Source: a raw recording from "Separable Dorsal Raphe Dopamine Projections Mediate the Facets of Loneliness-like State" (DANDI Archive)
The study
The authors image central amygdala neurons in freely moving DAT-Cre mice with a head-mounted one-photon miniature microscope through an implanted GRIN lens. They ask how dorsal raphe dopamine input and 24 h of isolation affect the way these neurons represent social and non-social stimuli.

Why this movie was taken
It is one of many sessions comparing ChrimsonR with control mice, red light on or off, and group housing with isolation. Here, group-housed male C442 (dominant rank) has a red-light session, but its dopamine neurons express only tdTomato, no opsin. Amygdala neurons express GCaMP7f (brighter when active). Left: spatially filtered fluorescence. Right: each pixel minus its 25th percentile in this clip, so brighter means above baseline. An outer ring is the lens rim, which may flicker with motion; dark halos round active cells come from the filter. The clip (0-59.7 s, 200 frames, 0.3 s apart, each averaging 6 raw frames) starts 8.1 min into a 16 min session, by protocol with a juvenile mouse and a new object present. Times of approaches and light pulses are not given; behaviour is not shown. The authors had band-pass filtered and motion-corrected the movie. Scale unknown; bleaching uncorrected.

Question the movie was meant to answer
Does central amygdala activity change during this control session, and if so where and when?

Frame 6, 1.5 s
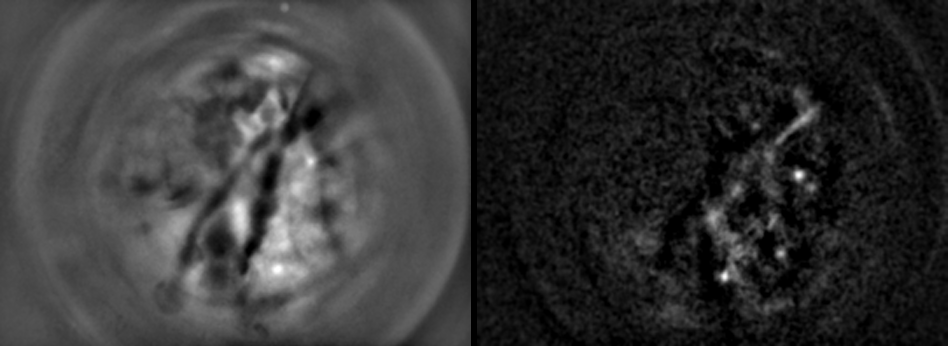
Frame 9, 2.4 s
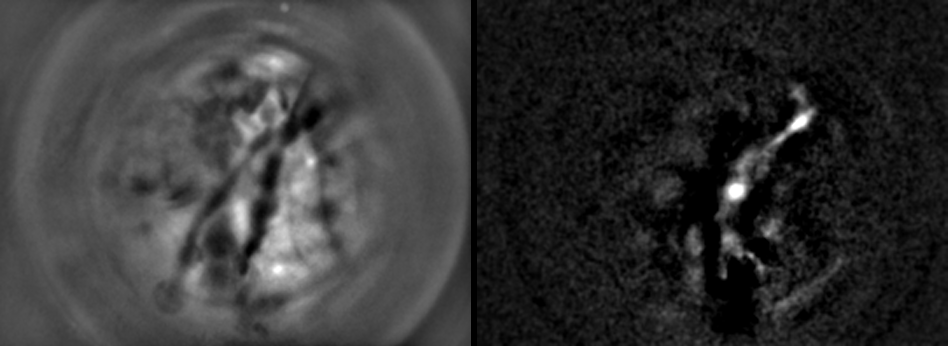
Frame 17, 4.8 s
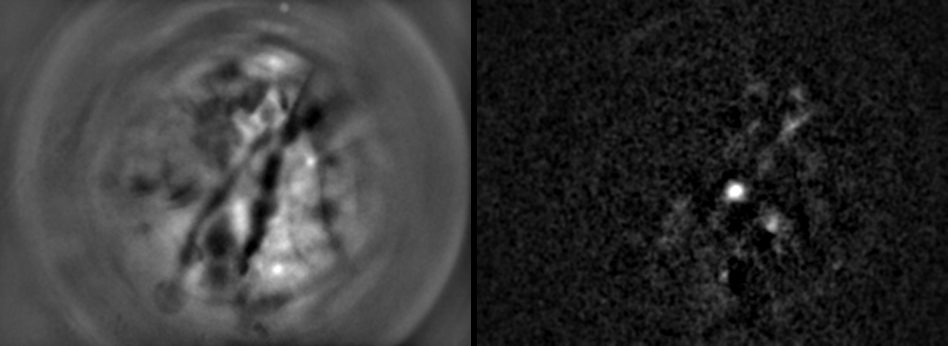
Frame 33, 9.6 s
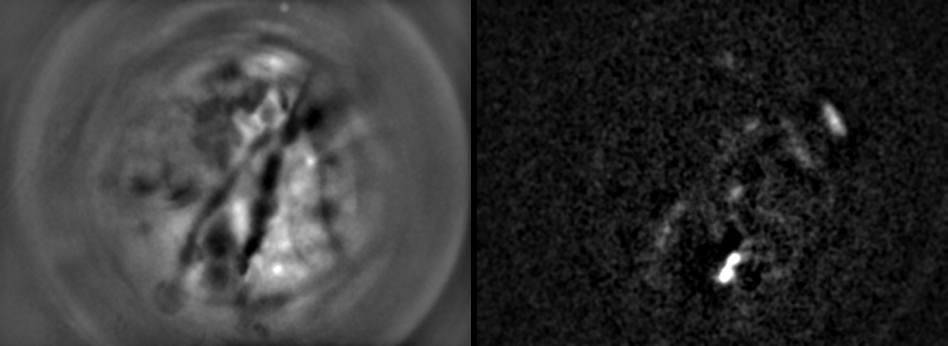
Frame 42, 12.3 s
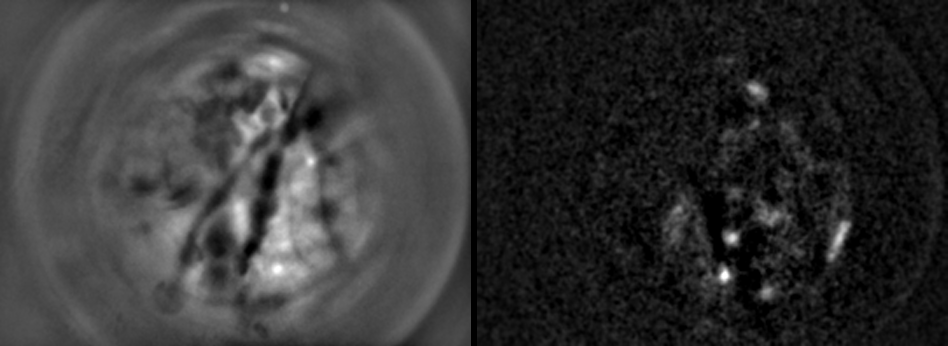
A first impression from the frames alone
A calcium event lasting over 10 s decays almost as a single exponential, which suggests slow clearance rather than tapering firing. Seen: the round source is faint at 1.5 s, peaks near 3.0 s and is still faintly visible in place at 11.7-13.5 s, later than the notes follow it. It does not clearly return. Inference: the notes' values (about 70% of peak at 4.8 s, half at 6.7 s, a quarter at 9.6 s) each give a time constant near 5 s. A firing rate that tapers arbitrarily need not give one constant rate. One large calcium load cleared slowly would, because of store release, strong buffering, high indicator level or an unusual cell type. The upper-tip cell (33-42.6 s) also leaves a long tail, while most nearby bursts halve in under a second. Known: GCaMP7f itself normally decays in about a second or less, so the indicator alone is unlikely to explain this.

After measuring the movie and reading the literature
One amygdala cell's slow, smooth calcium fade
One central amygdala cell brightened once over about two seconds and then faded smoothly for more than ten, but that single event cannot show whether its calcium was cleared slowly or whether it kept firing at a steadily falling rate.

The test that this claim most needs could not be run. It predicts that every event in the cell fades at one rate, but the cell gives one clear event here. In the same mouse after isolation, a brief spot about 8 px from its mapped site fades in 0.9 s. If that is the same cell, it counts against the claim; its identity is open.

What is seen is one event in one cell. It begins at 1.2 s, peaks at 3.0 s and reaches baseline near 19-20 s. The difference panel is clipped there, so I used the unsaturated panel. The spot stays compact and nearly still, and removing movement leaves the shape unchanged. Averaging six raw frames does not lengthen a decay, and subtracting a fixed baseline cannot curve one. The one-minute excerpt from a 16-minute session does limit us to a single event. The fade is close to one exponential, with a time constant of 5.0-5.7 s, though some traces prefer a slightly stretched form or an offset.

What is untested is the cause. If calcium left at 5 s, all the input would fall in the two-second rise. Simulated irregular firing and straight-line declines never looked this smooth. Yet fast, regular firing falling along an exponential, parabola or hyperbola did so in 23-93% of runs. A single rate therefore does not rule out tapering firing.

Other cells give mixed evidence. Of 25 positions with several well-fitted events, 20 show no clear change in decay and 5 do. The only slow position with two such events, in another mouse, gave 6.1 s twice, as a fixed rate predicts. The upper-tip cell gave 5.9 s here and 10.1 s in another session, with plateaus, which a fixed rate does not predict. Slow decays occur at 12 of 95 positions and in three of five other movies, so the target is unusual but not unique.

The paper analyses responses around social contact; the passages and captions I read do not treat decay times. Seconds-long calcium after bursts is known in accessory olfactory mitral cells (PMC4684409). Indicator decay lengthens with spike number, but far too little to explain 5 s. What remains new is one slow event in a central amygdala cell, without a mechanism. Whole-session raw traces of this cell would decide whether its rate is fixed.

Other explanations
1. Slow clearance of one load, about 40%. For and against as above; residual 0.246 exceeds pure decay with noise 0.20 (P=0.008) but not noise 0.23 (P=0.18). GCaMP response is nonlinear, so exponential fluorescence need not mean exponential calcium.
2. Smoothly falling regular firing, about 40%. Needs fast, regular spikes; no firing rates known for this cell.
3. Non-neuronal (astrocyte or perivascular) cell, about 13%. For: 1.8 s rise, isolated event, beside a vessel. Against: synapsin promoter, compact soma-like spot; no histology of this cell.
4. Motion, focus or vessel artefact, about 4%. For: field movement during the rise. Against: stable spot, motion near zero by about 5 s while the cell stays bright.
5. Display, baseline or averaging, about 3%: clipping affects only the right panel; averaging six frames leaves a 0.6 s decay at 0.6 s.
6. Red light: times unknown, no opsin; not testable.

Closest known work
Nearest opened: PMC4684409. Accessory olfactory mitral cells in slice keep dendritic-tuft calcium high after spike trains (tau 1.9 s, then 47 s) through slow sodium removal and the sodium/calcium exchanger. Same: seconds-long decay after a burst. Differs: tuft, biexponential, other cell type, simultaneous electrophysiology. Left as new: one such slow event described in a central amygdala cell in a moving mouse, without mechanism.
PMC4689513 (opened): primer on it.
PMC12045362 (opened): jGCaMP7f decay slows from 77 to 126 ms between 1 and 10 spikes in granule-cell boutons; same direction, far too small alone.
PMC10060165 (opened): jGCaMP7f half-decay 277 ms for one stimulus response; supports a faster indicator.
PMC6411154 (opened): central amygdala endoscopy with GCaMP6, events with tau above 0.5 s; no decay distribution in the passages read.
PMC6927941 (abstract only): striatal neurons with store-driven calcium events up to 300 s.
No paper found on decay kinetics of central amygdala calcium events in vivo.

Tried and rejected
Withdrawn after re-check: (a) my earlier statement that a fixed rate per cell is not the rule; by count 20 of 25 positions show no clear change. (b) The lower cell's 1.5 s value in the main clip and probably its 1.6 s value in other5: a separate source 13 px away peaks with the first and one 24 px away is active near the second. What remains is 3.1 and 2.1 s here, 3.5-3.9 s in other5. (c) The claim that a sudden stop in firing was excluded: step simulations passed all runs with the 1 s kernel because the fit window began at the end of the plateau; that case is uninformative. The simulations scored residuals only and did not require tau near 5 s.
Also rejected: clipped right-panel values; the 43-48 s bump as a repeat. Deconvolution with 0.5-2.5 s kernels gives a falling rate and does not discriminate. Automatic counts were not reviewed by eye, group positions within 6 px and may mix overlapping sources.

